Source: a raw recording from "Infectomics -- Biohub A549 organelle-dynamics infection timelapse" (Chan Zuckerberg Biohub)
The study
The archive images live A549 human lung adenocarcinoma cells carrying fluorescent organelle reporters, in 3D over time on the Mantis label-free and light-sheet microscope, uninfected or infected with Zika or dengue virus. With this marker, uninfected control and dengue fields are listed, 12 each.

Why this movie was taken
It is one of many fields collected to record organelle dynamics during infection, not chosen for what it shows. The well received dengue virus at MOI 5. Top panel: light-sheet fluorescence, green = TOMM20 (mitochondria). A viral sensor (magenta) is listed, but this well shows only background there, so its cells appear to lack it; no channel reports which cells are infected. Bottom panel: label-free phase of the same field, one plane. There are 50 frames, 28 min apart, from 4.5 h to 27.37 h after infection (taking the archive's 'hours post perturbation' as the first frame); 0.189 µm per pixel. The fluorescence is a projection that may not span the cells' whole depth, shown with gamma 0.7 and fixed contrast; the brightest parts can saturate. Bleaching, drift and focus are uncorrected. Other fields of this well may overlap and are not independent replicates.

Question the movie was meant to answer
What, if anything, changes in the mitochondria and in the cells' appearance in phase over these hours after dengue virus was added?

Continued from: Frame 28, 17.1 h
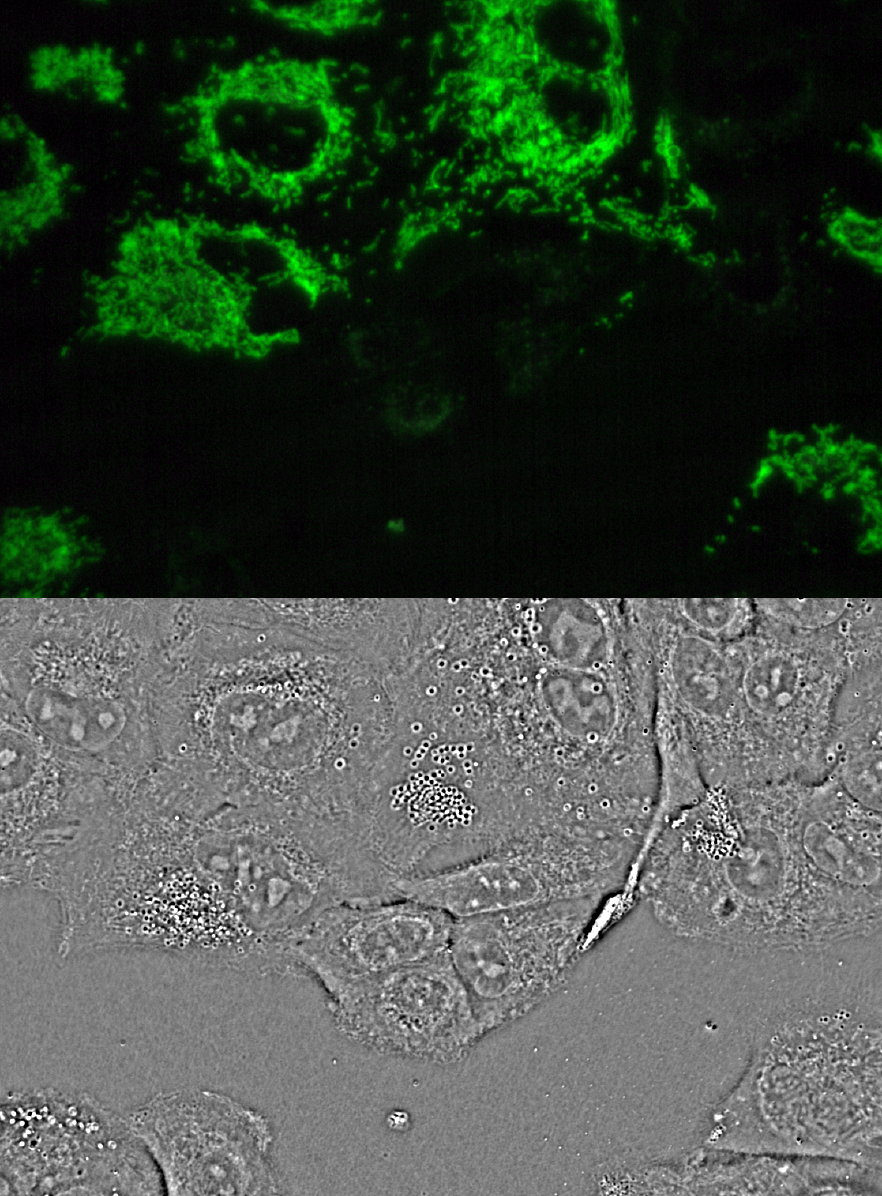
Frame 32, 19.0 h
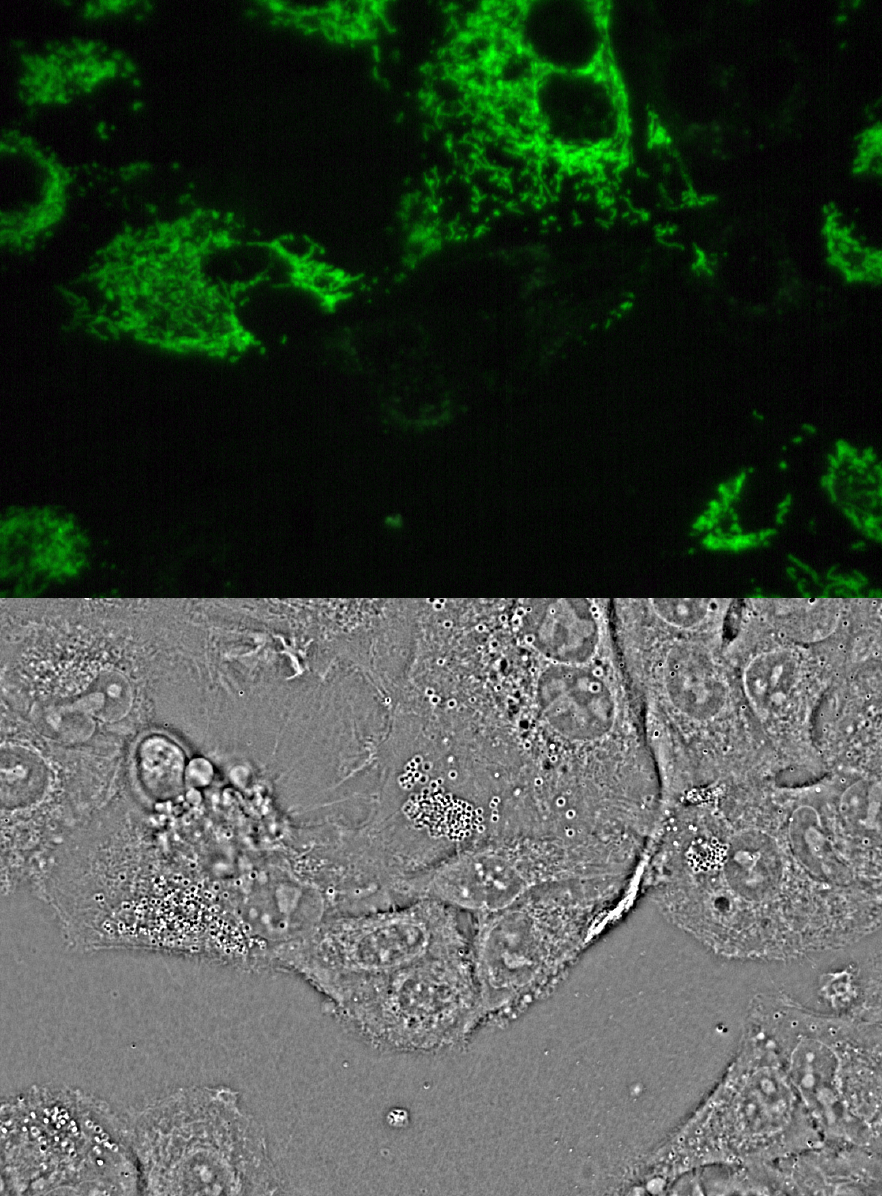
The upper daughter of the large droplet-rich cell dies, probably by apoptosis, about 7 h after it was born. At 18.5 h it is still spread, its mitochondria ringing the nucleus as rods and short threads; by 19.0 h it has collapsed into blebs and refractile fragments against its sister, leaving fibres on bare substrate. Caspase-driven actomyosin contraction typically produces such blebbing, but no death marker confirms it. The remains carry almost no TOMM20 signal, so the reporter may have been lost from ruptured or degraded mitochondria, or the body lifted out of the imaged depth. Dengue infection activates caspase 3 in A549 cells in other work [PMC4696832], yet one death cannot implicate it, and the sister keeps a dense network.

The lower-right cell divides quickly: rounded with a visible chromosome plate at 17.6 h, two daughters by 18.0 h, both inheriting mitochondria and respreading.

The binucleate cell's peripheral mitochondria are most broken up at 18.0 h, when more than 80 separate pieces average about 2 µm. By 19.0 h there are fewer, some joined into branched threads, and the average is near 2.7 µm. A brief shift toward DRP1 fission that fusion then reverses would explain this, though a focus change could contribute.

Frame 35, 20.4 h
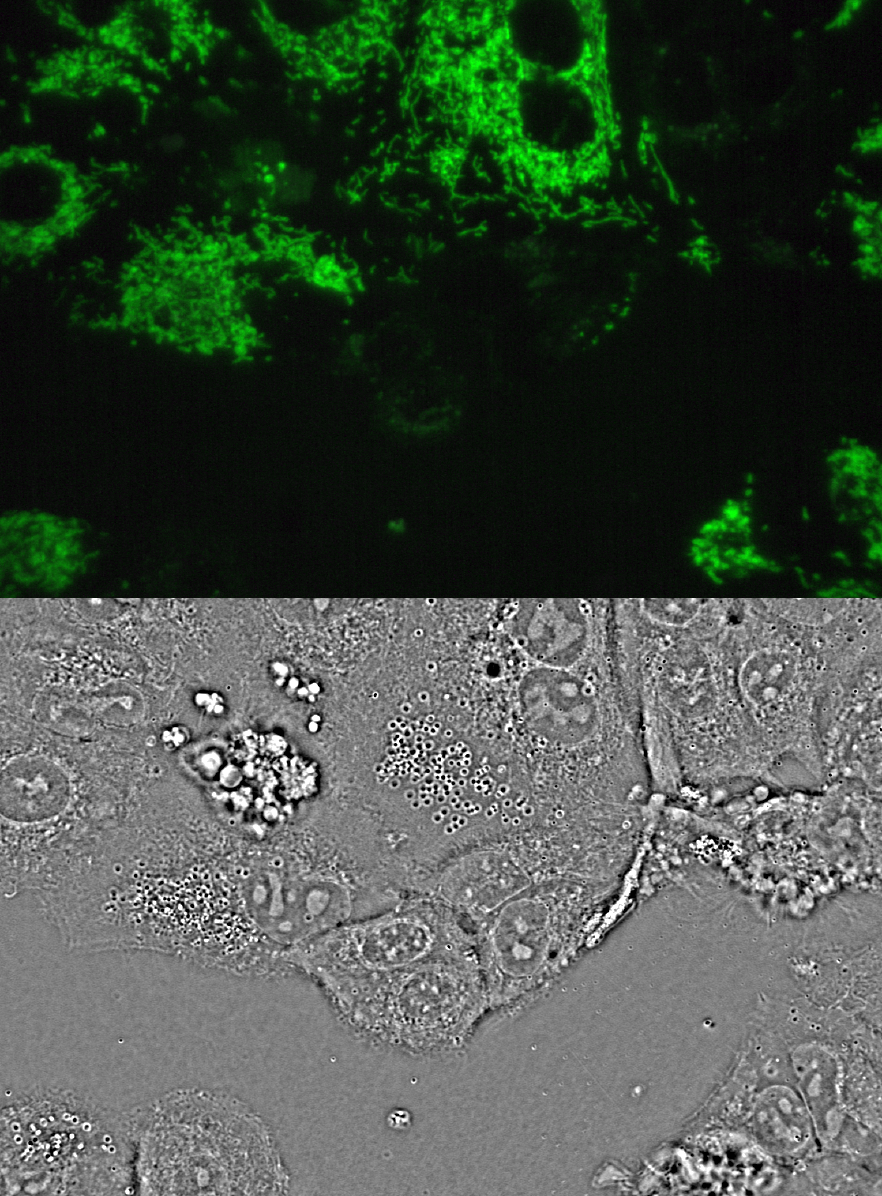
Cell death is probably spreading to a second site. The weakly labelled cell beside the narrow cell's tail, with a droplet cluster next to its nucleus, stays spread through 19.9 h. By 20.4 h it has collapsed into a crowded, blebbing mass trailing retraction fibres, which fits apoptotic contraction better than smooth mitotic rounding. A bottom-edge cell becomes a refractile heap at 19.4 h and stays so, but too little is visible to call it dead. Clustered deaths could reflect dengue, stress or illumination, and infection status is unknown.

The first dead daughter condenses into a tight heap of apoptotic bodies. Faint diffuse TOMM20 signal and a few puncta now lie there, so the reporter was not wholly lost. Its sister remains spread, with threaded mitochondria and droplets.

The binucleate cell's mitochondria form long threads along its lower margin, while the nearby droplet cluster disperses without obvious loss. Neighbours' mitochondria also reach toward the vacated area, probably as these cells spread into it.

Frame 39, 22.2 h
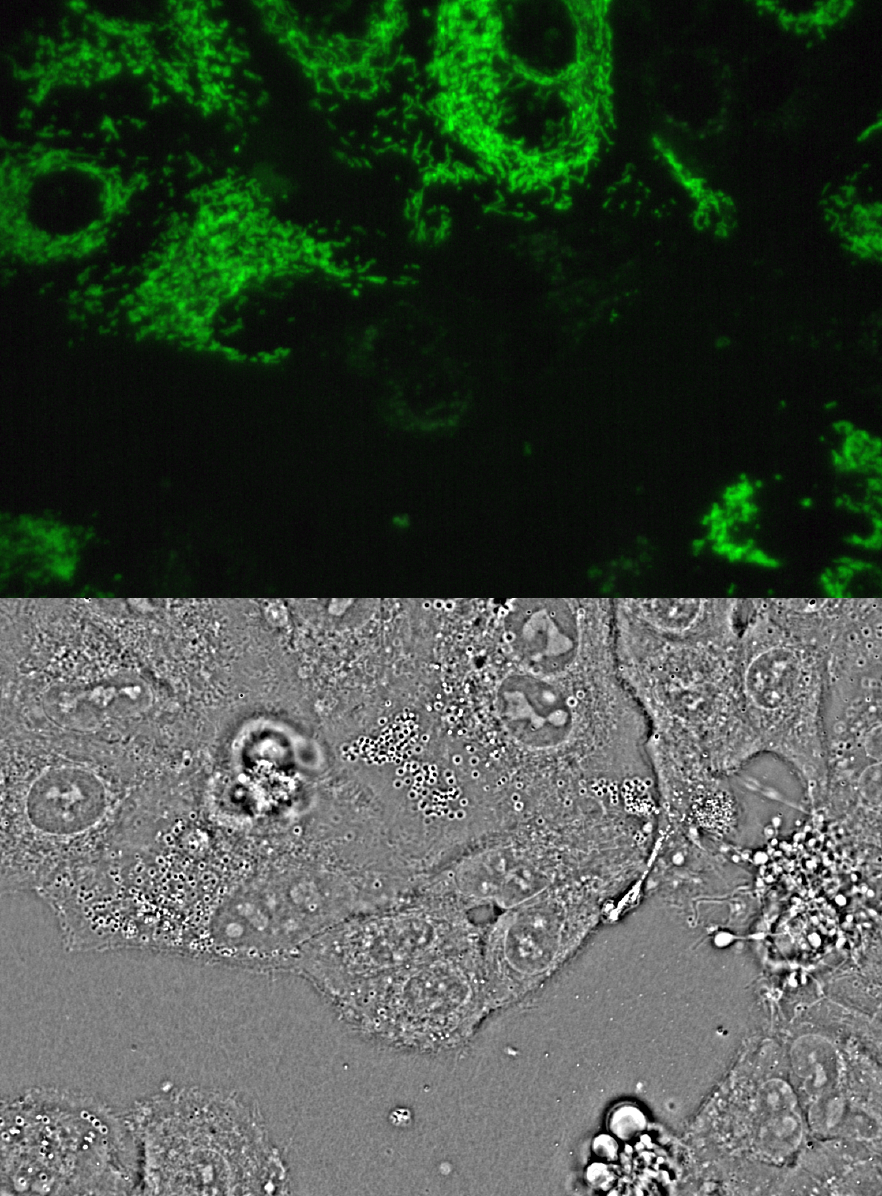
The second collapse now looks like completed death. By 20.8 h the weakly labelled cell has pulled its body into a compact, blebbing mass, opening bare substrate, and by 22.2 h it bristles with beaded, bleb-tipped extensions, as apoptotic cells can form while disassembling. The bottom-edge cell inflates large smooth blebs by 21.3 h that persist, making its death likely too. The first corpse shrinks and goes out of focus, its TOMM20 puncta fading by 21.8 h into weak haze, probably through degradation or lifting off. These deaths still lack a marker of cause or infection.

A droplet cluster stays behind at the tip of a narrow, TOMM20-labelled process while the second cell retracts, so it more likely belonged to the narrow cell than to the dying one.

The surviving sister's mitochondria extend two arms around its nucleus, and its droplets spread out along the free edge. The binucleate cell's long marginal threads persist to 21.3 h, then largely withdraw toward the nuclei as droplets regroup, without clear network collapse.

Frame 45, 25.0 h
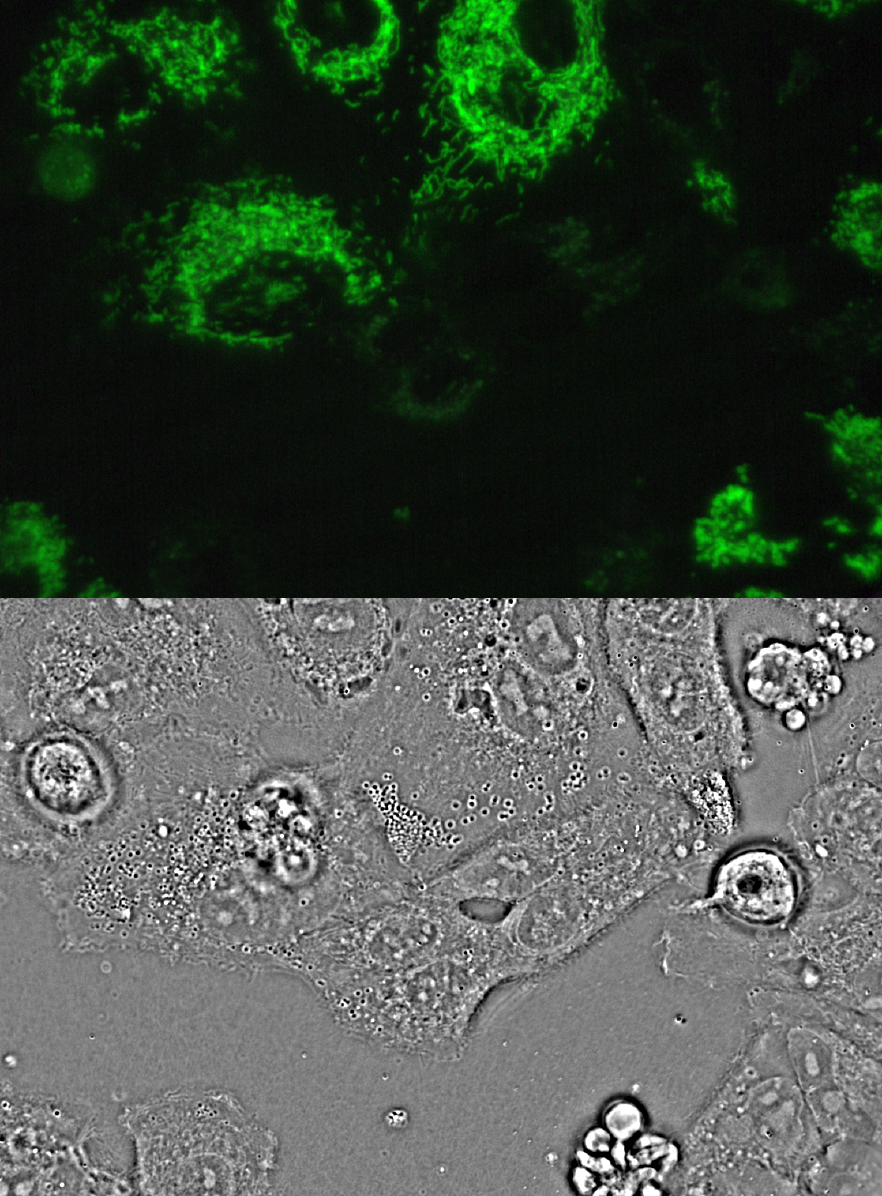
Two more cells probably die, and two corpses now show what follows blebbing. The labelled cell left of the surviving sister stays spread through 23.2 h, its mitochondria ringing the nucleus without obvious prior collapse. By 23.6 h it is a blebbing heap with clumped mitochondria, and by 25.0 h a smooth sphere with only diffuse TOMM20 haze. The second dead cell likewise loses its beaded extensions and becomes a sphere by 24.1 h. Secondary necrosis, when an uncleared apoptotic cell loses membrane integrity and swells, would fit both. The haze could reflect broken-down mitochondria or a body above focus.

At the upper right, a dim cell still spread at 24.1 h is a cluster of blebs by 25.0 h. Accumulating deaths are compatible with dengue cytopathology, but stress or phototoxicity remains possible.

The narrow cell's tail detaches by 23.2 h, and its mitochondria and droplets compact together. The surviving sister's mitochondria nearly encircle its nucleus, and the binucleate cell keeps long threads, so survivors show no general fragmentation.

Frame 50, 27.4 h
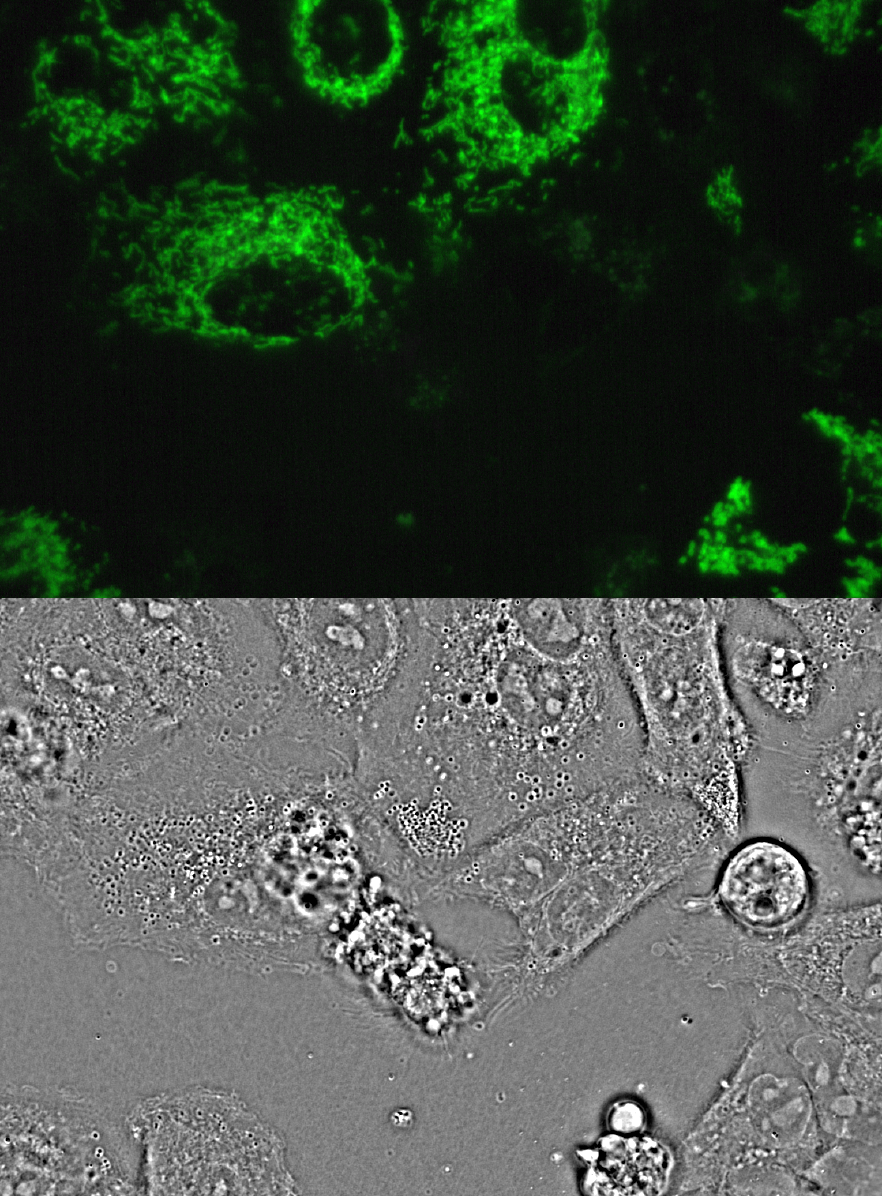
Cell death now reaches the weakly labelled front group. Both left-hand front cells, probably sisters born near 14 h, stay spread through 26.0 h. By 26.4 h one is a blebbing heap while the other has narrowed, and by 26.9 h both form one fragmented mass trailing fibres, with their faint TOMM20 signal nearly gone. The right-hand pair survives and stays spread. At the right edge, a labelled cell's mitochondria look punctate by 26.0 h; by 26.9 h only scattered signal remains as phase shows a granular heap. Mitochondrial fragmentation may have preceded this collapse, though rounding or focus could look similar.

The left corpse still holds its diffuse TOMM20 haze at 26.4 h, then loses most of it together with its smooth outline by 26.9 h. Simultaneous loss fits late lysis, but lifting or displacement remains possible.

The surviving sister's mitochondria close around its nucleus as a threaded ring and its droplets remain abundant. The movie ends with accumulating deaths but no shared mitochondrial change in survivors; attributing the deaths to dengue needs infection markers and the uninfected controls.

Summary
These A549 cells kept rebuilding their mitochondrial networks while the field went from dividing to dying. From 4.5 to 9.6 h, mitochondria followed cell shape: the narrow cell aligned them in an advancing process, then withdrew them with it, probably along microtubules. Several cells at the margins rounded and re-spread by 8.7 h, probably dividing, and between 11.0 and 18.0 h at least five more clearly divided. The large droplet-rich cell shows the cycle best. Its threads became short rods as it rounded (11.0–11.5 h), probably through mitosis-linked DRP1 fission. Both daughters inherited mitochondria by 12.0 h, and threads returned by 12.4 h. In the binucleate cell, separate peripheral mitochondria averaged about 4 µm near 11.5 h, fell to about 2 µm at 18.0 h and were nearer 3 µm again by 20.4 h. From 19.0 h, about eight cells collapsed into blebbing heaps, probably by apoptosis. Some became smooth spheres with diffuse or lost TOMM20 signal, which fits secondary necrosis. Survivors still held threads, rods and abundant refractile bodies, probably lipid droplets, at 27.4 h.

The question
This movie answers partly. It shows what changed, but not whether dengue caused it. Surviving cells show no shared, lasting mitochondrial elongation, fragmentation or perinuclear collapse (4.5, 15.7, 27.4 h); most changes accompanied division, migration or spreading. In phase, the clear late change is accumulating death (19.0, 20.4, 23.6, 25.0, 26.9 h), with no general droplet loss: resolved droplets stay numerous and keep their size. Most dying labelled cells kept organised mitochondria until shortly before collapse; the right-edge cell, punctate by 26.0 h, may be an exception.

Three uninfected fields of one well kept dividing and showed only two clear deaths between them, both by about 22 h, whereas a second field of this dengue well showed at least six, beginning near 10 h. Virus-related death is therefore more likely than imaging damage alone. A well-to-well difference remains possible, and a dengue field with the viral sensor showed only about two deaths. One uninfected cell also acquired short, swollen mitochondria, so that shape alone does not report infection. In other work dengue's protease cleaved mitofusins, impairing fusion and worsening death in A549 cells [PMC4696832]; nothing here tests that. Deciding needs infection markers, and deaths counted per cell in every control and infected field.

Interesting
1. Deaths come after the wave of divisions, and sister fates vary. The droplet-rich cell's upper daughter died about 7 h after birth while its sister survived; the left front pair, probably sisters, died together near 26.4–26.9 h. The left-edge cell died without a division in view. Division might influence susceptibility, or infection load might be inherited. Timing: fairly sure; link: weak. Track lineages across infected and control fields with caspase and viral antigen markers.

2. The lower daughter received the denser droplet cluster (12.4–13.8 h), and it was the survivor. Unequal inheritance could buffer lipid stress, or be coincidence. Inheritance: moderately sure from one phase plane; protection: a guess. Use a neutral-lipid dye in 3D and block droplet formation.

3. TOMM20 signal in corpses became diffuse or faded within hours (19.0–22.2, 23.6–26.9 h). This could mark outer-membrane breakdown or reporter degradation, or bodies lifting out of depth. Mechanism: low confidence. Image full depth with a matrix marker, a membrane-integrity dye and caspase inhibition.

